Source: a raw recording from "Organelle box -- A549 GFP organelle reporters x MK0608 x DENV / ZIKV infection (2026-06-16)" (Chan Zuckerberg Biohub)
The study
Live A549 human lung adenocarcinoma cells, each well with one GFP organelle marker and one mCherry virus reporter, are filmed in 3D on a spinning-disk confocal. Wells combine MK-0608, an inhibitor of viral genome replication, or DMSO vehicle with no infection or with dengue or Zika virus.

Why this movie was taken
It is one of 16 fields of well D5 (Zika virus plus 30 uM MK-0608), part of a systematic collection and not chosen for what it shows. Top left: GFP-TOMM20 (mitochondrial outer membrane), a maximum projection that may miss part of the cells' depth. Top right: label-free phase, one plane. Bottom left: mCherry pAL17, a Zika translocation sensor; from general knowledge, such sensors are anchored in the endoplasmic reticulum and enter the nucleus once cut by the viral protease. Bottom right: merge, GFP green, mCherry magenta. Four frames at 0, 6, 12 and 18 h after the first; filming began a few hours after virus was added, dose not given. 0.353 µm per pixel; gamma 0.7, fixed contrast, bright parts may saturate; no bleaching, drift or focus correction. Cells can move, divide or detach unseen between frames. Fields of one well may overlap and are not independent replicates.

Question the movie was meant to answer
With Zika virus and MK-0608 both present, where is the sensor signal and how do the mitochondria look over 18 h, and does either change?

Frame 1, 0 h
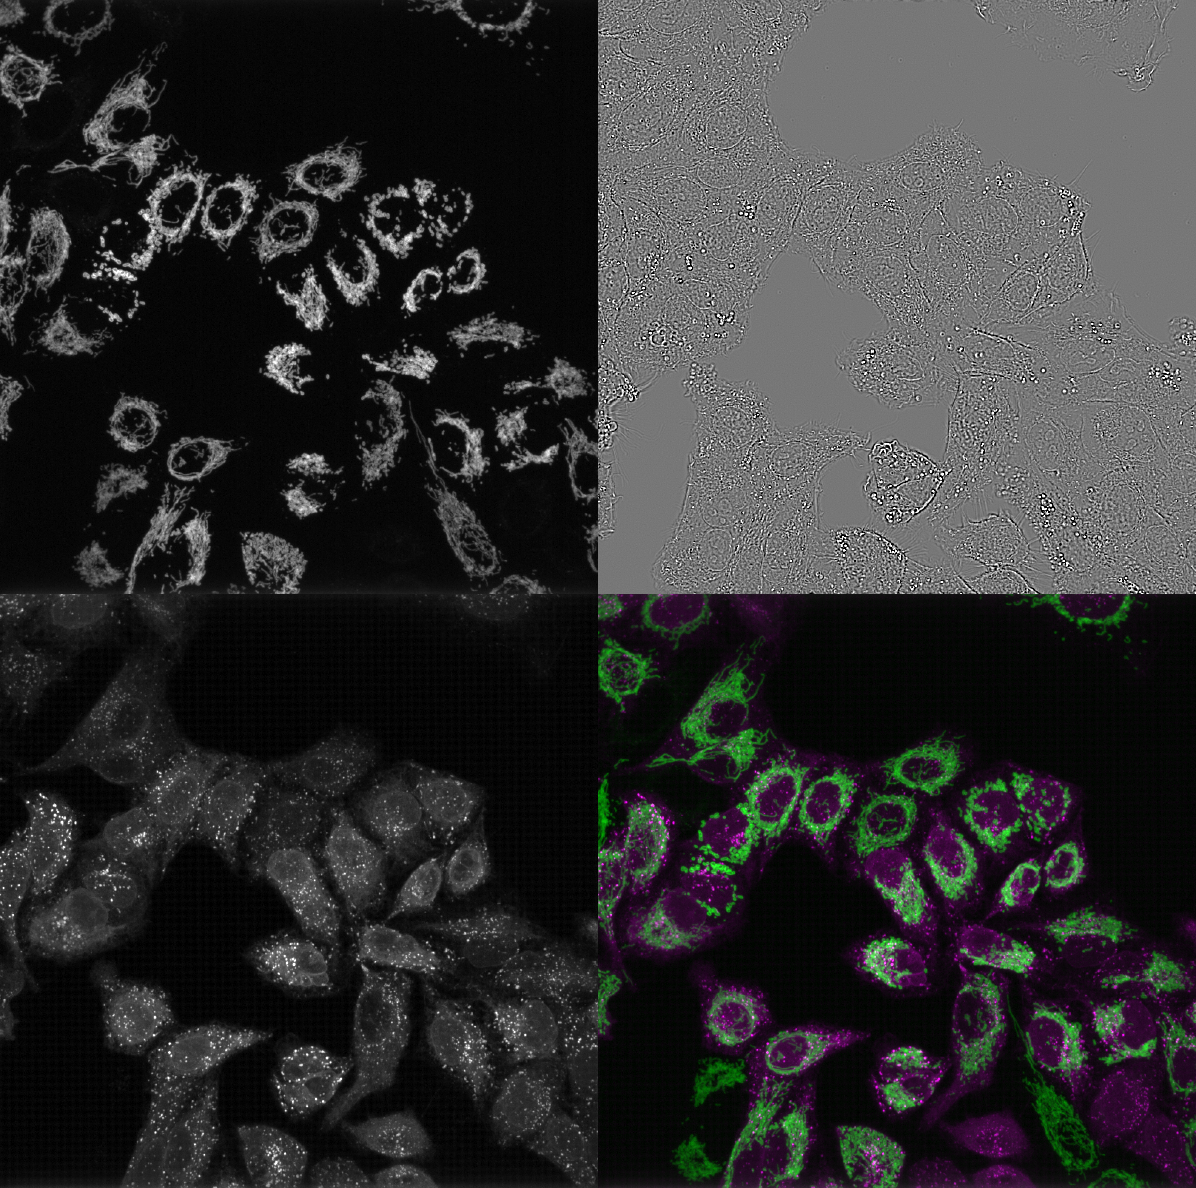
These A549 lung epithelial cells can support Zika, whose incoming RNA is translated at the ER into a polyprotein that the viral NS2B-NS3 protease helps cut. MK-0608, a nucleoside analogue, should block the viral polymerase from copying that RNA, so little protease should build up and most of the ER-anchored sensor should stay uncut and outside the nucleus. The experiment asks whether that holds for 18 h, and whether the mitochondria, which constantly fuse and divide, keep their form.

A few hours after virus was added, the cells are spread in a patchy sheet with open gaps. The sensor fills the cytoplasm diffusely and gathers in bright puncta, probably lysosomes or sensor aggregates. Many nuclei are outlined and some match or slightly exceed their surroundings, but none stands out as strongly filled, so I see no clear sign of widespread cleavage; low-level cutting can't be excluded, especially without the uninfected control.

TOMM20 shows mostly threadlike networks wrapped around nuclei. A few cells, in the left cluster and at the upper right edge of the sheet, instead carry short, swollen, rounded mitochondria. Their fission-fusion balance or health already differs, but virus, drug, reporter expression and ordinary stress are all possible causes. Some cells express little of one reporter.

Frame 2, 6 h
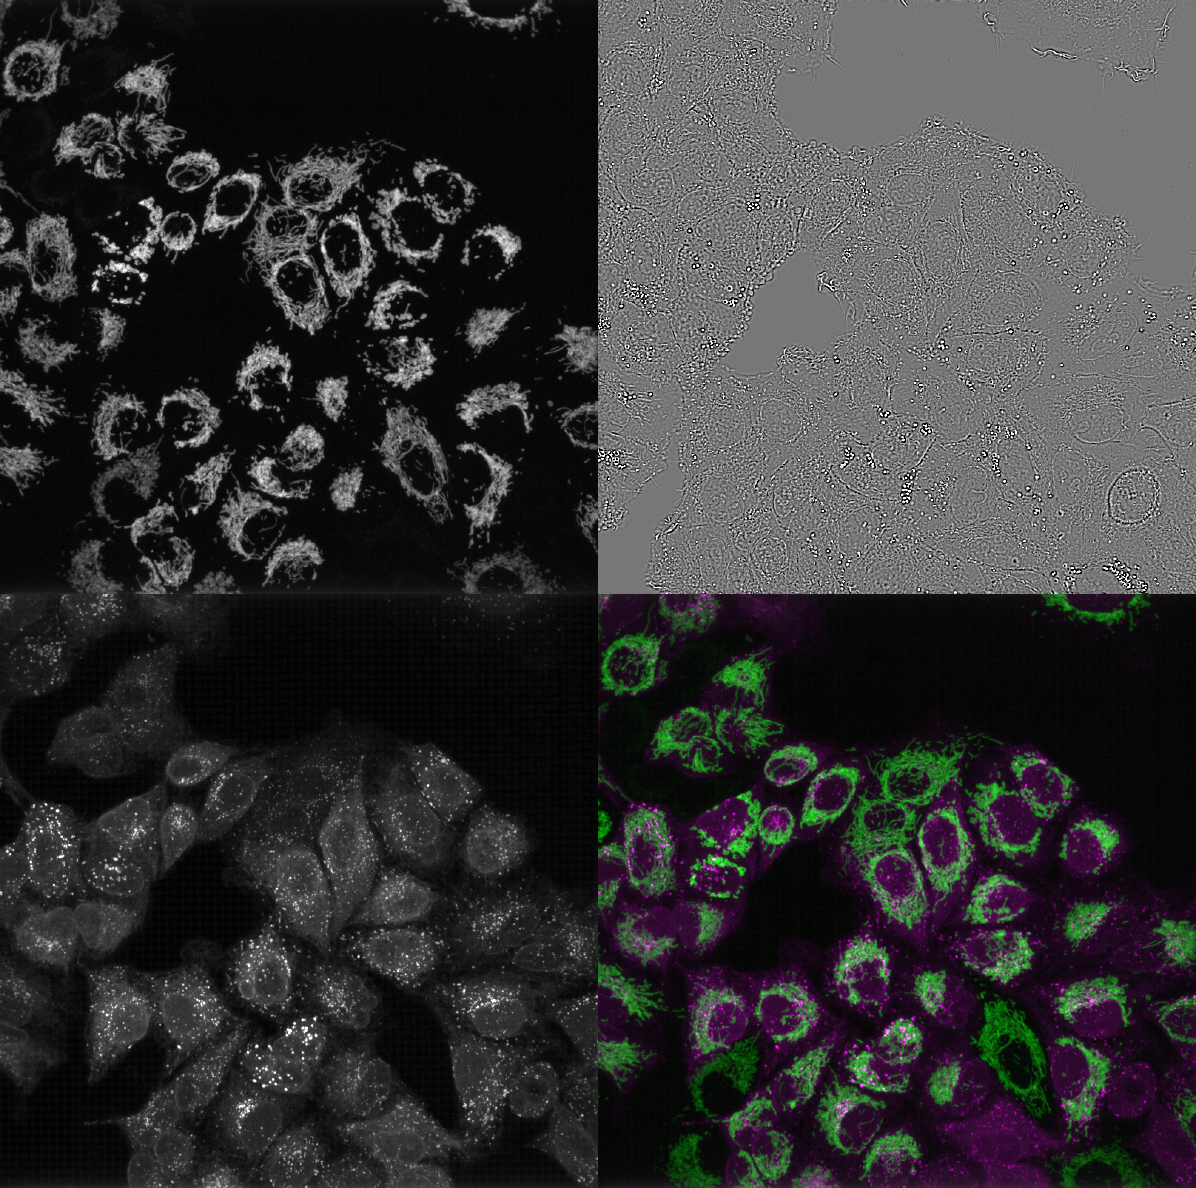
The cells are still crawling and filling their territory. The central gap has roughly halved, from about 1,500 to 700 µm², and more cells occupy the lower sheet. At least one cell, at the lower right, has rounded up with sensor excluded from its middle, as expected of mitosis, so the sheet is probably dividing as well as migrating.

The sensor keeps the same distribution, with diffuse cytoplasm, bright puncta and outlined nuclei. A few nuclei are about as bright as, or slightly brighter than, their cytoplasm, but none fills strongly. Little protease has therefore acted yet, but this can't be credited to MK-0608: in a Zika well with vehicle alone, nuclei are also mostly unfilled at this time. Two adjoining cells (or one binucleate cell) low in the sheet carry unusually large, bright puncta, probably sensor aggregates or lysosomal accumulation rather than cleavage; the rounded cell seen there at 0 h had similar puncta, so they may be its daughters.

Most TOMM20 networks remain threadlike. The left cluster's mitochondria are still fragmented and now look more clumped, and short mitochondria persist at the upper right edge. This is a lasting state in a minority, not a wave of fragmentation spreading through the sheet; its cause remains open, and scattered cells with swollen, short mitochondria occur in an uninfected vehicle well too.

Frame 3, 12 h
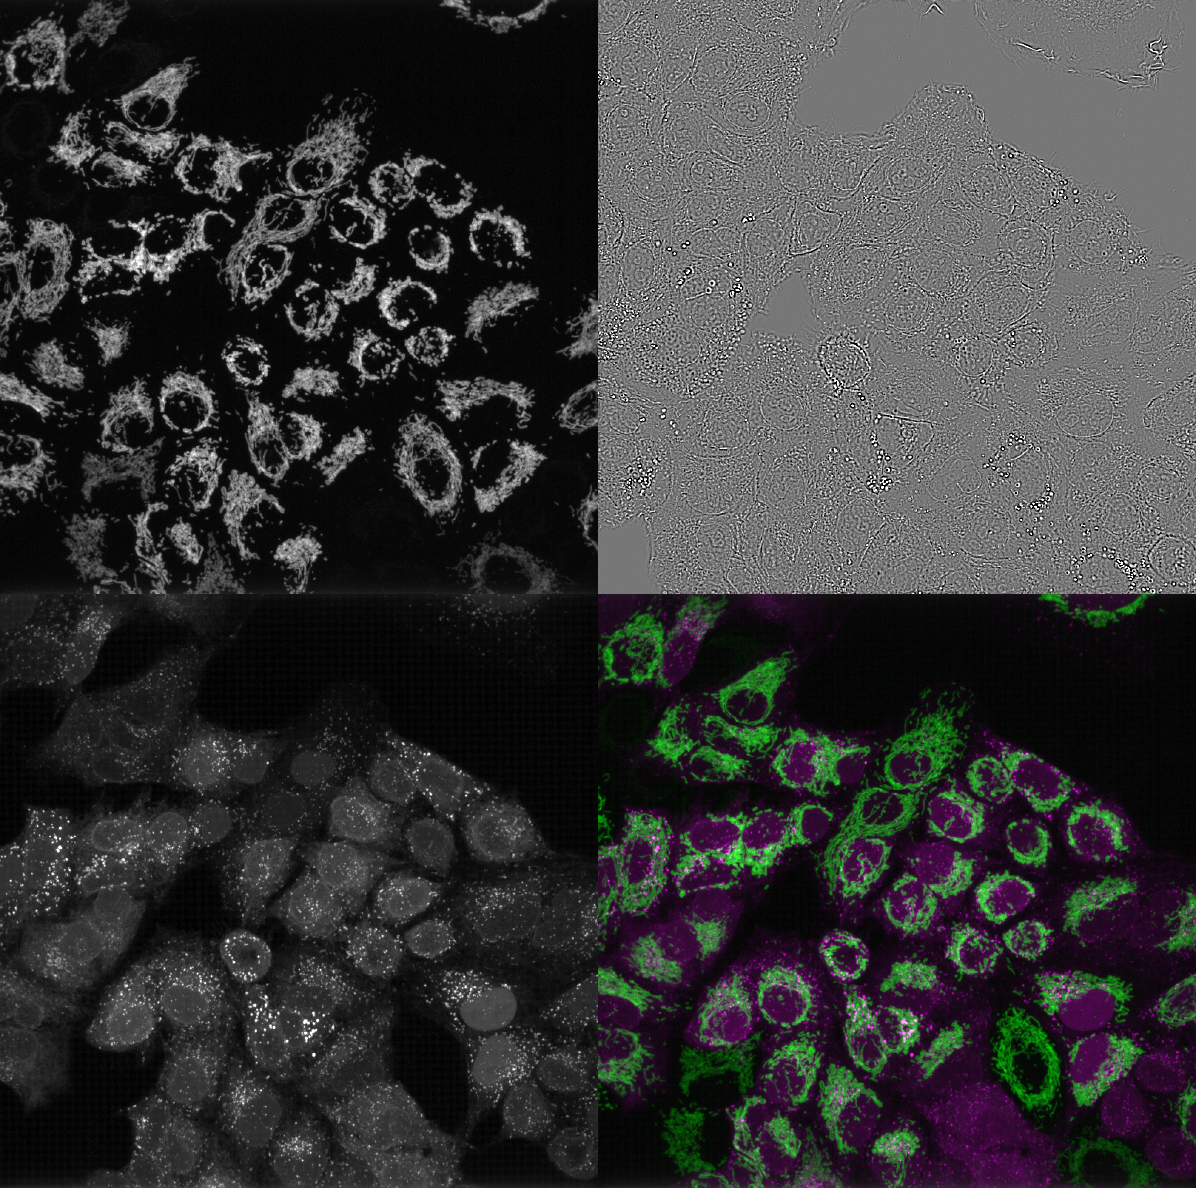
The sensor's distribution is beginning to shift: a few nuclei are now evenly filled and brighter than their cytoplasm, most clearly in two neighbouring cells at the lower right, at nearly twice the cytoplasm, and more faintly in others near the upper edge and lower right corner. A bright, compact cell at the lower left has a nucleus only about level with its cytoplasm. Protease cutting would produce this, perhaps using enzyme translated from incoming RNA or made because MK-0608 blocks copying incompletely. The weakly bright nuclei are less telling, because an occasional one also appears in uninfected wells. Most nuclei here remain unfilled, whereas over half are filled at this time in an infected vehicle well, so the drug is probably slowing the virus.

Short, rounded mitochondria now also appear in several compact cells of the central and right sheet, weakening my earlier view that fragmentation was confined to a stable minority. Some of these may be recent daughter cells, since more small cells are packed there. The left cluster's mitochondria look less clumped, but a neighbour with threadlike mitochondria has pressed against it and the original cells still carry short ones, so recovery isn't shown.

Cells have nearly closed the central gap; one beside it has rounded up with short mitochondria and a sensor-poor centre, probably entering mitosis, though stress is possible.

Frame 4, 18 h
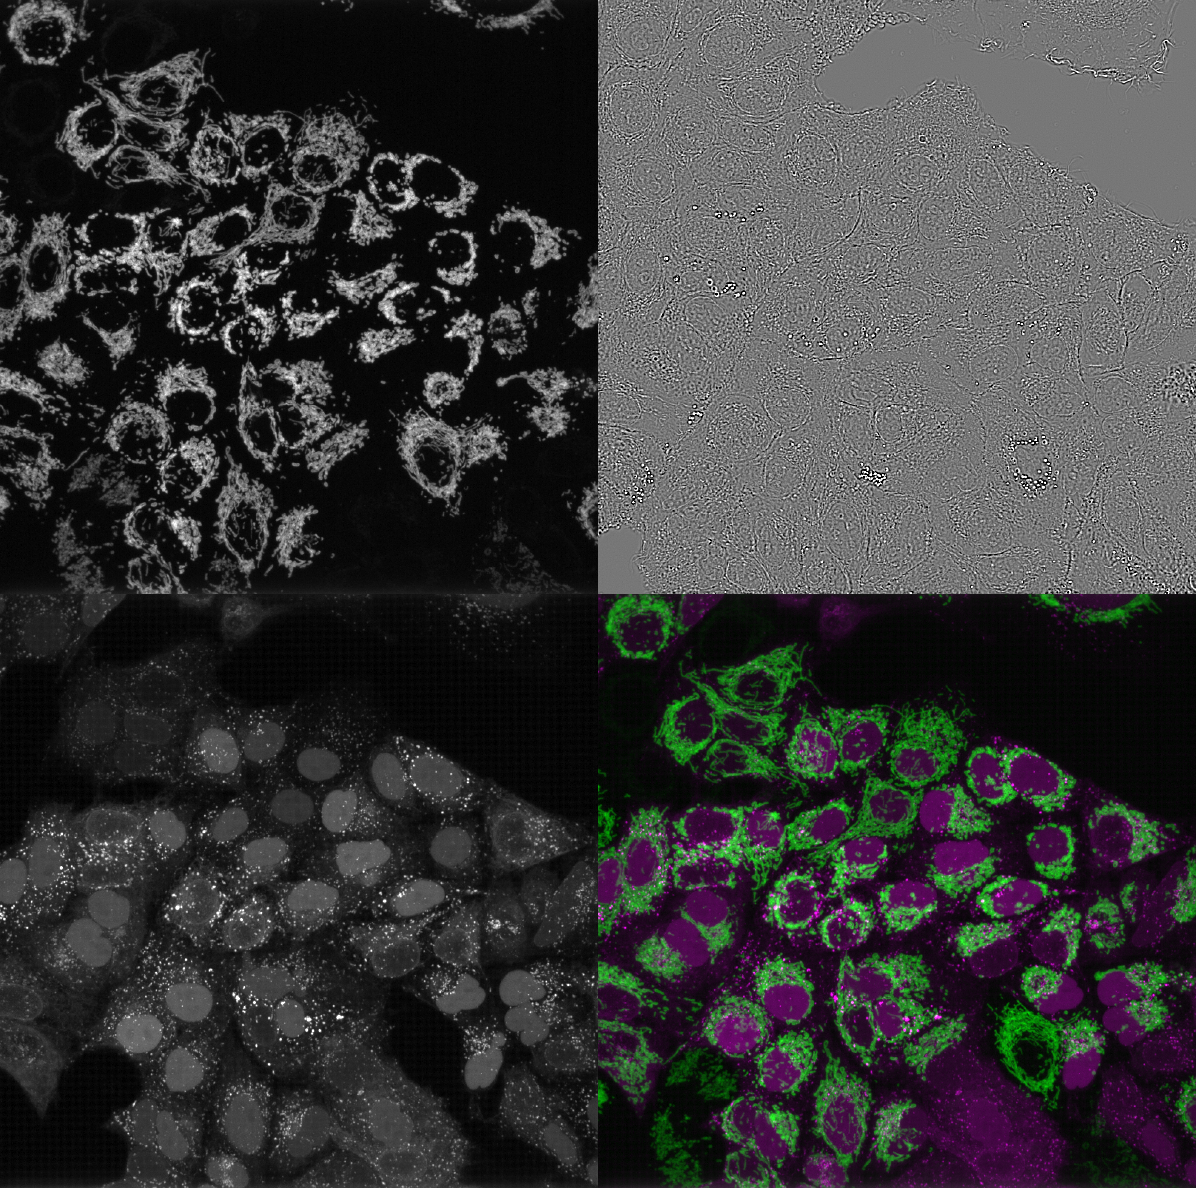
Sensor relocation has spread from a few cells to much of the sheet: about two thirds of nuclei are now smooth, filled and at least 1.5 times as bright as their cytoplasm, from the upper middle through the centre to the lower left and lower right, while cytoplasmic signal has dimmed. Viral protease is therefore probably cutting the ER-anchored sensor. Leakage, crowding and mitosis explain it poorly, because equally packed uninfected wells, with or without drug, show almost no filled nuclei at this time. So late a rise suits protease from RNA copied despite MK-0608 better than translation of incoming RNA alone. Filling is still weaker than in an infected vehicle well, so the drug looks partly effective. Puncta persist; nuclei of the left cluster and many at the right edge remain unfilled, and the upper-left cells, which express little sensor, are at most slightly filled.

Mitochondria look shorter and thicker in more central cells, suggesting that fission there outweighs fusion or the organelles are swelling, but the change averaged over the field is small. Long threads persist in the upper-left cells and in the cell nearly lacking sensor, but also in a lower cell whose nucleus is moderately filled. Conversely, the left cluster's mitochondria have been short since 0 h, yet its nuclei are still unfilled. The link is therefore loose, and virus, drug or crowding could contribute.

The central gap has closed; the rounded cell beside it is no longer recognisable, and two neighbours with rich puncta might be its daughters.

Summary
A549 cells translate incoming Zika RNA at the ER into a polyprotein that the viral NS2B-NS3 protease helps cut. MK-0608 should stop the polymerase from copying that RNA and so limit protease; cutting would free the ER-anchored sensor to enter nuclei. At 0 and 6 h, the sensor was mostly cytoplasmic and punctate, and no nucleus was strongly filled. By 12 h a few nuclei were evenly filled, and by 18 h about two thirds were, from the upper middle through the centre to the lower left and lower right, while cytoplasmic signal dimmed. The left cluster and many right-edge nuclei stayed unfilled. Uninfected wells of the same experiment, with or without drug, show almost no filled nuclei at 18 h, so protease made despite the drug is the best explanation.

Mitochondria were mostly threadlike at first, with short, rounded ones in a left cluster and at the upper right edge. Compact central and right cells also carried short forms by 12 h, and more appeared to by 18 h, though long networks persisted and the field average changed little. The cells meanwhile spread, packed together and probably divided, closing the central gap between 12 and 18 h, so most still looked viable.

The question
The movie answers the question partly. The sensor does change place: it is cytoplasmic and punctate at 0 and 6 h, fills a few nuclei at 12 h, and fills most at 18 h, although puncta persist and some nuclei stay unfilled. Set beside other wells, the filling depends on virus and is slower and weaker than with vehicle: about a fifth of nuclei exceed 1.5 times their cytoplasm at 12 h, against about three fifths in one vehicle field. MK-0608 thus seems to delay rather than abolish protease activity, but one or two fields per condition, each well differing in density, can't give its potency. In Vero cells the same compound cut Zika RNA strongly but not completely at 22 µM (PMC4862633). Mitochondria change less uniformly: networks dominate early, and short or thick forms become more common in central cells at 12 and 18 h. The movie can't show that virus causes this, because short forms also occur in uninfected wells, there is no viral RNA measurement, and there are only four time points.

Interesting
1. Neighbouring cells differ in nuclear sensor: most of the centre fills while the left cluster and many right-edge nuclei don't. Upper-left nuclei look weak partly because those cells express little sensor. Uneven virus uptake or drug activation could explain the rest. I am fairly sure of the difference, not the cause. Staining NS3 and viral RNA in these same cells after filming would test it.

2. The left cluster's mitochondria are short and rounded from 0 h, yet its nuclei remain unfilled at 18 h, while some filled cells keep long threads. Short mitochondria therefore needn't follow from viral protease; stress or reporter expression could produce them. The cluster looks less clumped from 12 h, but a threadlike neighbour has joined it, so I no longer read this as recovery. My confidence is moderate. Imaging every few minutes with a membrane-potential dye would show whether these mitochondria are depolarised or merely dividing often.

3. Several cells with filled nuclei, especially at the lower right, hold their mitochondria mostly on one side of the nucleus. Viral remodelling of the ER could push organelles aside, but similar crescents are common in uninfected wells, so ordinary cell polarity or crowding is the simpler explanation. Scoring this asymmetry against nuclear sensor in infected and mock wells, with ER and double-stranded RNA labelled, would show whether infection adds to it.

